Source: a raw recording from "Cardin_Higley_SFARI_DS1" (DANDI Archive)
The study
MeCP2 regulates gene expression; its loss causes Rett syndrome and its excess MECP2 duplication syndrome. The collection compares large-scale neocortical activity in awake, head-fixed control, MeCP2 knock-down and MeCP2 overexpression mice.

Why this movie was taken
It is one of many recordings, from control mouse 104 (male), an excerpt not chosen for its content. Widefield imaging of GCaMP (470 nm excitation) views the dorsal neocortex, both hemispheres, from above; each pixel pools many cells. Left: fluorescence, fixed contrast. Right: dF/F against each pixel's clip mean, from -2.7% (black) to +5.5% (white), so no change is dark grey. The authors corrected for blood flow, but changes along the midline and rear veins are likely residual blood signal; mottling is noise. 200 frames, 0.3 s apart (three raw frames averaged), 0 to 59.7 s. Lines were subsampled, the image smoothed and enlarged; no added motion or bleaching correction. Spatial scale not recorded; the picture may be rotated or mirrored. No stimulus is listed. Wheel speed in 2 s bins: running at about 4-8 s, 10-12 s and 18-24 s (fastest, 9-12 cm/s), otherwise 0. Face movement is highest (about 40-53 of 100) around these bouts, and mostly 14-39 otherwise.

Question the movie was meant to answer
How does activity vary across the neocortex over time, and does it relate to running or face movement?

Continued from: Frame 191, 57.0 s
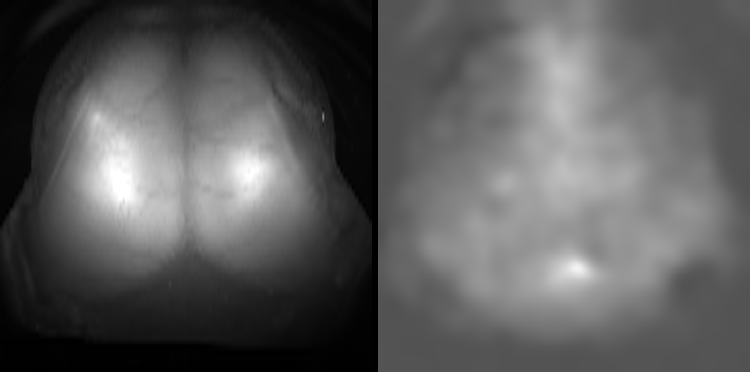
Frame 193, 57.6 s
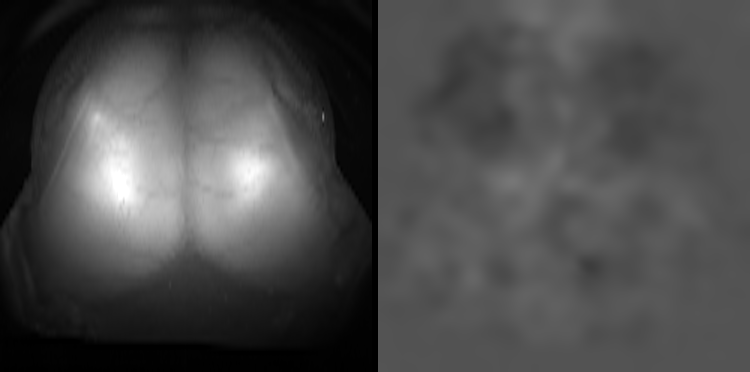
The cortex holds its widespread activation for one more 0.3 s step, then loses nearly all of it by 57.6 s, with no running recorded. At 57.3 s a central focus stands out in each hemisphere, probably limb sensorimotor neurons, stronger on the side opposite the small focus at 57.0 s. The notch is almost unchanged then, so its residual signal poorly explains this pairing. The foci are modest, but they qualify my last note: limb territory does join in, perhaps through a brief posture adjustment or paw movement without stepping.

By 57.6 s central and posterior cortex is near its mean, while paired frontal-to-anterolateral areas fall slightly below it. Waning arousal or motor drive could reduce firing this broadly, but so complete a loss in 0.3 s is abrupt for GCaMP decay alone. The notch flips from bright to slightly dark in the same step, so residual blood signal or a correction error probably exaggerates the collapse, and likewise the preceding rise; in-plane brain shift is too small to do so.

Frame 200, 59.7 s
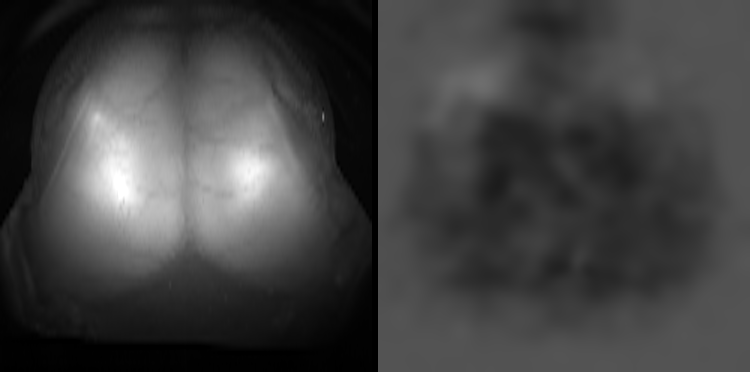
The cortex sinks into another trough, centred on the limb sensorimotor territory that briefly activated at 57.3 s. By 58.2 s a low focus appears in each hemisphere. At 58.8 s lateral and frontal cortex is back at or above its mean, yet both foci stay low, so those neurons probably remain less active while shared drive returns elsewhere. The deficit then spreads, covering central and posterior cortex on both sides by 59.7 s and sparing anterolateral areas, perhaps face or whisker cortex.

This resembles the post-run troughs but follows an activation without recorded running, so stepping is not required. Its onset about a second after the foci peaked also fits delayed, imperfectly corrected blood flow, and high expression there may exaggerate it. The foci persist while the notch fades from bright at 58.2 s, so brain shift explains them poorly; late frontal-midline darkening may still be vascular.

Across the clip, strong activation accompanies running, but large swings also occur at rest; links to face movement remain unresolved.

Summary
The awake mouse's dorsal neocortex shares activity between hemispheres through thalamic input, callosal links and neuromodulators; GCaMP reports the resulting calcium in pooled neurons, slowed by its decay. While the mouse stood still, cortex slid from mild posterior activation (0 s) into a low state (about 3 s). Around each run it activated widely (4.8, 10.5, 18.3 s), then often narrowed to a central focus in each hemisphere, probably limb sensorimotor cortex (5.4, 11.7 s). The longest run carried surges near 19, 21.3 and 23 s, ending with only faint foci (23.7 s). After each run cortex sank into a trough, with central territory among the deepest areas (8.4-9.0, 13.2-16.8, 24.9-27.0 s). At rest it kept fluctuating within fractions of a second: paired anterolateral frontal rises (28.8, 31.5, 35.4, 42.0, 45.0 s), central rises (29.7, 36.6, 45.9 s), lows at 30.6, 48.6 and 56.1 s, and a broad activation at 57.0-57.3 s that ended in another trough (59.7 s). Residual blood signal probably exaggerated several swings, especially at the midline and the dim rear notch; in-plane brain shift was too small to explain them.

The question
The movie answers partly. Activity varies within a second, usually bilaterally but with regional differences: central foci dominate at 11.7 s, anterolateral frontal patches at 35.4 s, and medial-central patches at 45.9 s. Its relation to running is clear in size: cortex averages about 2% above its mean in running bins and 0.5% below it otherwise, and troughs follow all three bouts. Small rises also occur without running (9.3, 17.4, 36.6 s), as does a larger one at 57.0 s. Three bouts in one mouse and 2 s wheel bins prevent firm timing or causal claims. Face movement peaks around running, so the two cannot be separated there. At rest the link is weak: the two brightest bins after the last run (52-54 and 56-58 s) have raised face movement, but so does the deep low at 48.6 s, and the anterolateral rises come when face movement is low.

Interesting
1. The limb territory seems to swing both ways, bright during runs (11.7 s) and low afterwards (13.2-16.8, 59.7 s); another recording of this mouse shows central-deep troughs after running too. This could mean movement drive followed by suppression. Confidence is moderate for the pattern, low for the cause: delayed blood flow or high expression could contribute. Simultaneous 405 nm or reflectance imaging, GFP controls and electrode recordings would test it.

2. At rest, anterolateral frontal cortex and central limb cortex take turns: in five of six anterolateral rises a central rise follows 0.9-1.5 s later (for example 35.4 then 36.6 s). An internally generated sequence between premotor or orofacial and limb networks could produce this. Confidence is moderate for the split and low for the order, which was found by inspection and was not evident in a rest period of this mouse's other recording. Many rest periods, atlas registration, sensory mapping, and paw, jaw and whisker video would test it.

3. The strongest activation without running (57.0-57.3 s) falls in a bin of raised face movement, so face movement or posture without stepping may recruit the same widespread state. Confidence is low: the rest correlation depends on two bins. Full-rate wheel, pupil and face traces aligned to many events, with acetylcholine or noradrenaline sensors, would test it.

